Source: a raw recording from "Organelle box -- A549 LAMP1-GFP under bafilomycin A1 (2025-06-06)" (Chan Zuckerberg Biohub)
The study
Live A549 human lung adenocarcinoma cells, with LAMP1 (a lysosome marker) endogenously tagged with GFP, were given bafilomycin A1 (5 or 50 nM), which blocks lysosomal acidification, or the vehicle DMSO. Filming started about 3 h or 20 h after treatment, with nine fields per condition.

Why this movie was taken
It is one of nine fields of uninfected cells in well 03, given 50 nM bafilomycin A1 20 h before the first frame; the other wells hold vehicle, the lower dose and the shorter treatment for comparison. Top left: LAMP1-GFP. Top right: brightfield, one plane. Bottom left: nuclear stain. Bottom right: merge, GFP green and nuclei magenta. Only 4 frames, at 20, 21.65, 22.65 and 23.65 h after treatment, so cells can move, divide or detach unseen between frames. Spinning-disk confocal, 0.349 µm per pixel. GFP is a maximum projection that may not span the whole cell depth. Fluorescence is reduced in size and shown at gamma 0.7 with fixed contrast; the brightest parts can saturate. Bleaching, drift and focus are not corrected. Fields of one well may overlap and are not independent replicates. The recording was not chosen for what it shows and may be uneventful.

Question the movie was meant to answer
How do the distribution, size and brightness of the LAMP1-GFP signal, and the cells themselves, look after about 20 h in 50 nM bafilomycin A1, and do they change over the next few hours?

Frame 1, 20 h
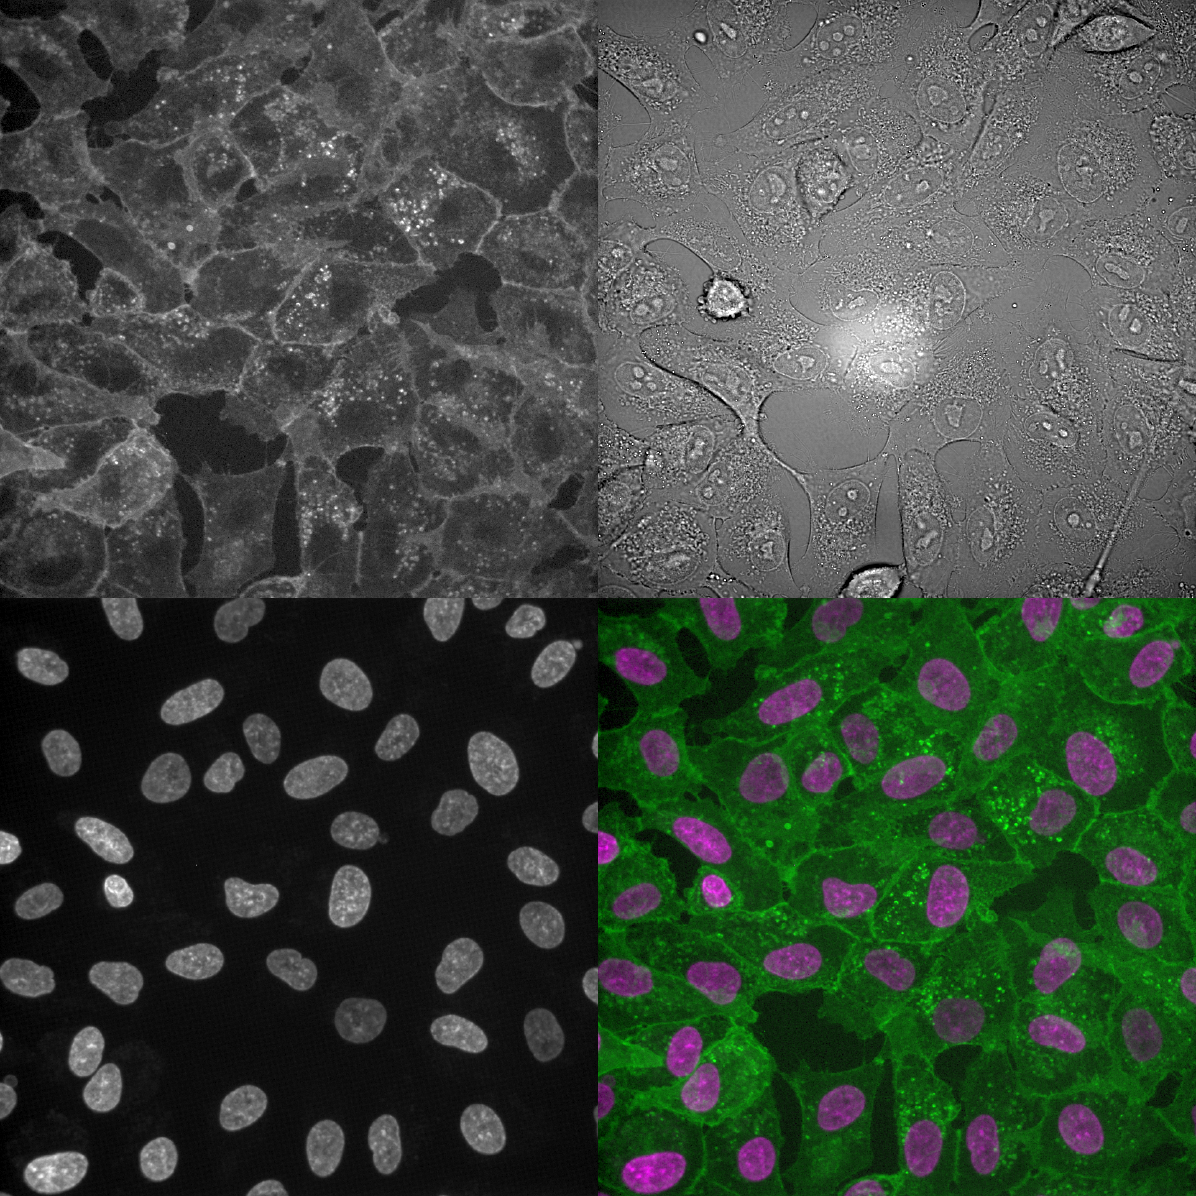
These A549 cells carry GFP on their own LAMP1, a heavily glycosylated protein of the late endosome and lysosome membrane. Normally the V-ATPase pumps protons into these organelles, activating the hydrolases that digest endocytosed and autophagic cargo. Bafilomycin A1 blocks that pump; in other cells, lumenal pH then rises, undigested material accumulates, and lysosomes often swell. The experiment asks how the LAMP1 compartment and the cells look after 20 h of this block, and whether they are still changing.

LAMP1 now occupies two pools. Discrete puncta lie around and beside the nuclei, large and bright in a few cells but small and faint in many neighbours, so the response is uneven. LAMP1-GFP also outlines cell borders and spreads diffusely, indicating a substantial plasma-membrane pool. The vehicle fields examined from this experiment look different: nearly every cell holds a dense perinuclear cluster of bright puncta, with weaker borders and diffuse signal. Long bafilomycin therefore probably shifts LAMP1 from lysosomes toward the surface. Lysosomal exocytosis, or newly made LAMP1 stalled on its route through the surface, could do this; neither is visible here.

Most cells remain flat and attached, with intact interphase nuclei, clear nucleoli and granular perinuclear cytoplasm, probably packed with vesicles. No mitotic figure is evident. One rounded cell with a blebbed edge has a small, intensely stained nucleus; it may be dying, but cells that contract can bleb without dying.

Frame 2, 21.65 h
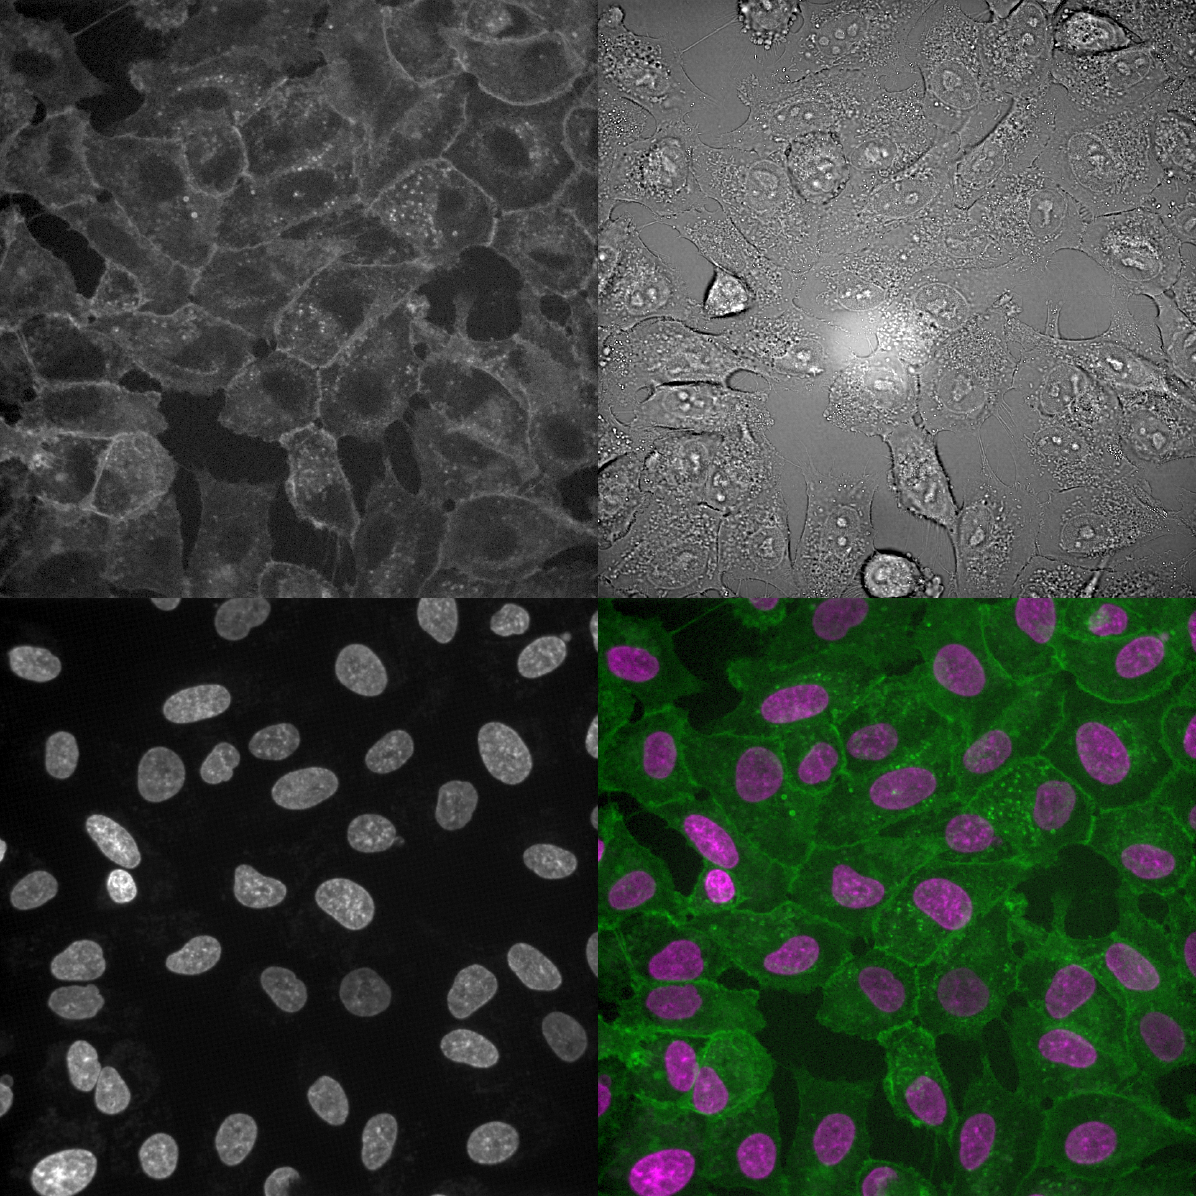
The LAMP1 compartment looks less punctate across the monolayer, while the surface pool persists. Cells that held large bright puncta at 20 h now show fewer, fainter ones, including the most heavily loaded cell; the brightest puncta lose roughly 40% of their contrast and borders about 20%. Lysosomes fusing with the plasma membrane or dispersing could contribute, but borders dim rather than brighten, and puncta also fade over this interval in vehicle cells. Bleaching therefore probably explains most of the loss, perhaps with a focal change, so I would not read it as lysosome loss caused by the drug.

The cells still have working adhesion and contractility. At the upper edge a cell that was spread at 20 h has rounded up with a blebbed margin, opening a gap crossed by a thin LAMP1-positive strand, probably a retraction fibre. Neighbours slide past one another elsewhere, and one cell below the centre has pulled in its margins and become a thicker spindle, its nucleus moving with it. Nuclei remain intact, with no mitotic figure evident.

The small blebbed cell is now smooth and tapered; its nucleus remains compact and bright but unfragmented, which favours reversible contraction over death.

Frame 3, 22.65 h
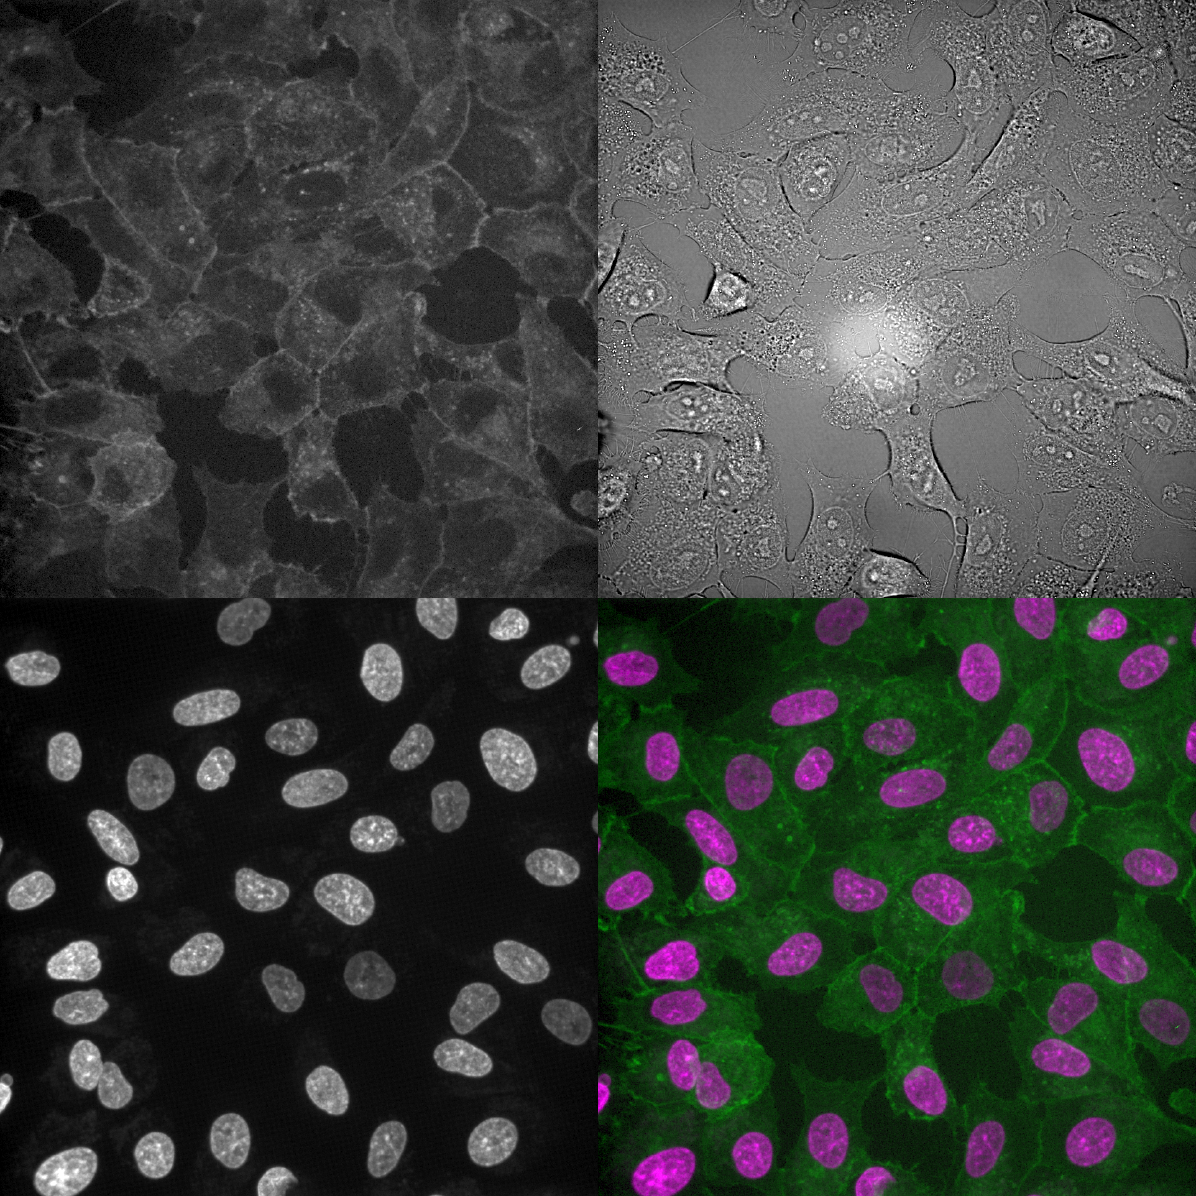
LAMP1-GFP has weakened further in puncta and at cell borders, by about a quarter in each. Vehicle fields lose signal over the same hour, so GFP bleaching fits best; it would also hide any modest transfer of LAMP1 from lysosomes to the surface, and true LAMP1 loss is not excluded. Nuclei brighten by about a quarter on average and roughly double in some cells, most likely because the live cells go on taking up DNA dye, as vehicle cells do too. The most heavily loaded cell still keeps a faint cluster of puncta beside its nucleus, so the compartment has not vanished.

The sheet keeps rearranging: open spaces beside the spindle cell and toward the right have widened as neighbours drew in their margins. The cell that had rounded up and blebbed at the upper edge has spread again, so that rounding was reversible. Near the left edge, thin LAMP1-GFP-positive strands cross bare substrate, probably retraction fibres carrying surface LAMP1, and the rim of a thick, rounded body now enters the field there. The rounded cell at the lower edge has flattened somewhat, which argues against its dying, though its nucleus is cut by the edge. Several cells show dark perinuclear vesicles, as before; these could be swollen endolysosomes or lipid droplets, and LAMP1 does not clearly outline them. The compact-nucleus cell remains attached and unfragmented.

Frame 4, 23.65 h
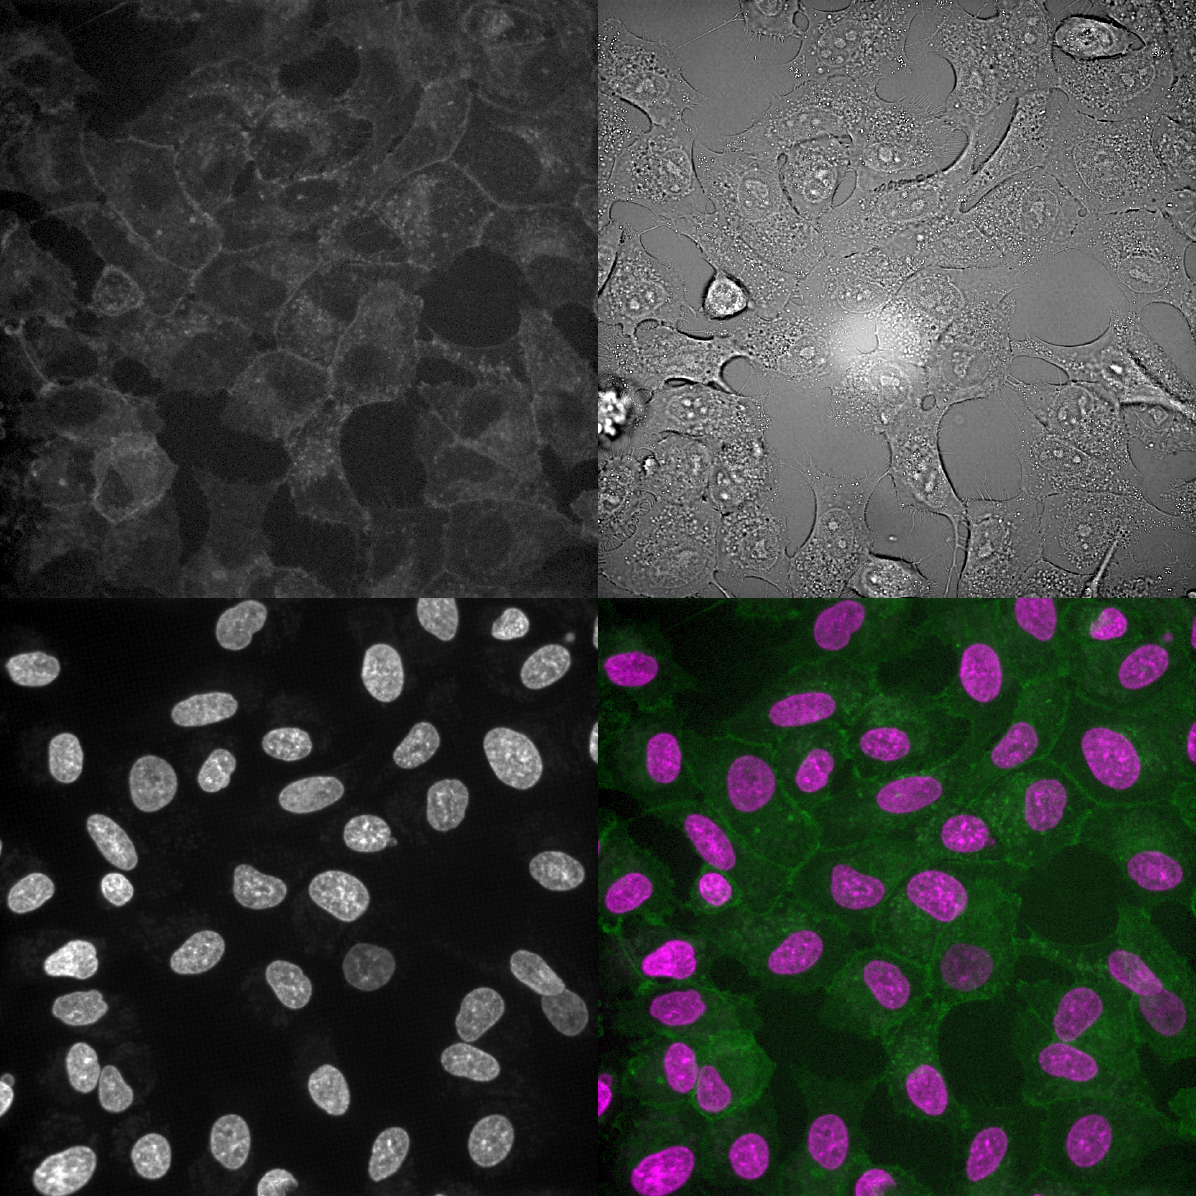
The monolayer keeps rearranging, so after nearly 24 h in the V-ATPase inhibitor the cells still power adhesion and motility. The gap near the top has widened and the one beside the spindle cell persists, but bare substrate grows less over this hour than before. At the right a nucleus has elongated and now overlaps its neighbour's, suggesting that one cell is sliding over the other.

LAMP1-GFP weakens further in puncta and borders alike, again with no gain at the surface. The most heavily loaded cell still holds scattered puncta. Several previously dim nuclei brighten while most change little, which fits uneven dye uptake. Vehicle cells also lose GFP signal, so the decline cannot be read as LAMP1 turnover caused by the drug.

The compact-nucleus cell has rounded up, with LAMP1 tracing a small, tight outline. Its nucleus remains unfragmented and not mitotic, so it may be losing adhesion, but death is not shown. The thick body at the left edge now extends further into view, blebbed and refractile; it is probably a dying or detached cell, although no condensed nucleus is visible there. Most other cells stay spread, with interphase nuclei.

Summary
Lysosomes need the V-ATPase to acidify their lumen and digest cargo; LAMP1 marks their membrane and traffics partly through the cell surface. At 20 h in bafilomycin A1, these A549 cells held LAMP1-GFP both in scattered perinuclear puncta, very uneven from cell to cell, and along cell borders and in a diffuse pool. Vehicle cells in the fields compared held it mainly in dense perinuclear clusters of bright puncta. By 21.65 h the puncta had lost roughly 40% of their contrast and the borders about 20%; both pools dimmed further at 22.65 and 23.65 h, though the most loaded cell kept some puncta. Vehicle cells faded too, so bleaching probably dominates this decline and could hide a modest transfer to the surface.

The cells themselves stayed mostly attached, with intact interphase nuclei. They moved and drew in their margins, so bare substrate grew from roughly 4% to 10% of the field, and by 23.65 h two nuclei at the right overlapped. A cell at the upper edge rounded up and blebbed by 21.65 h, then spread again by 22.65 h. One compact-nucleus cell went from blebbed and rounded to tapered and back to rounded without nuclear fragmentation. A blebbed body, probably a dying or detached cell, came into view at the left edge from 22.65 h.

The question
This movie, read against companion fields, answers it partly. At 20 h LAMP1-GFP lies in many small puncta and fewer large ones, with strong variation between cells, plus a clear surface and diffuse pool. Puncta carry about half as large a share of the signal as in two vehicle fields (about 8% against 18–20%). A second 50 nM field and one 5 nM field at 20 h share this pattern, while one 50 nM field at 3 h keeps bright puncta, so the shift probably needs more than 3 h and already occurs at 5 nM. With one or two fields from single wells, this is a strong lead rather than proof. The later fading is not specific to bafilomycin. Most cells look viable and gaps widen, but cell rounding is not specific either: in one 20 h vehicle field many cells rounded up and blebbed by 22.65 h.

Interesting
1. LAMP1-GFP outlines cell borders and, from 21.65 h, thin strands over bare substrate. The border and diffuse pools are stronger than in the vehicle fields compared, so blocked acidification probably sends LAMP1 to the surface by exocytosis or slows its retrieval. I am confident of the pool, fairly confident of the drug link, and not of the route. Surface staining of unpermeabilised cells with an antibody to lumenal LAMP1, with and without drug, would test it.

2. No mitotic figure appears among roughly 40 nuclei in any frame. V-ATPase inhibition depletes usable iron in other human cells (PMC5391204), and mTORC1 signalling may suffer, so proliferation may have slowed. But two vehicle fields, with roughly 20–30 nuclei each, show no clear mitosis either, so four frames are simply too few. EdU labelling, phospho-histone H3 and iron rescue would test it.

3. One nucleus near the centre keeps a small bud or adjacent DNA-stained body in every frame, and nuclei at the upper right and left edge have similar bodies. They could be micronuclei, common in cancer lines, or DNA that lysosomes failed to degrade. A vehicle field shows such a body too, which favours ordinary micronuclei. Lamin and LAMP1 co-staining, and counts against vehicle, would separate these.

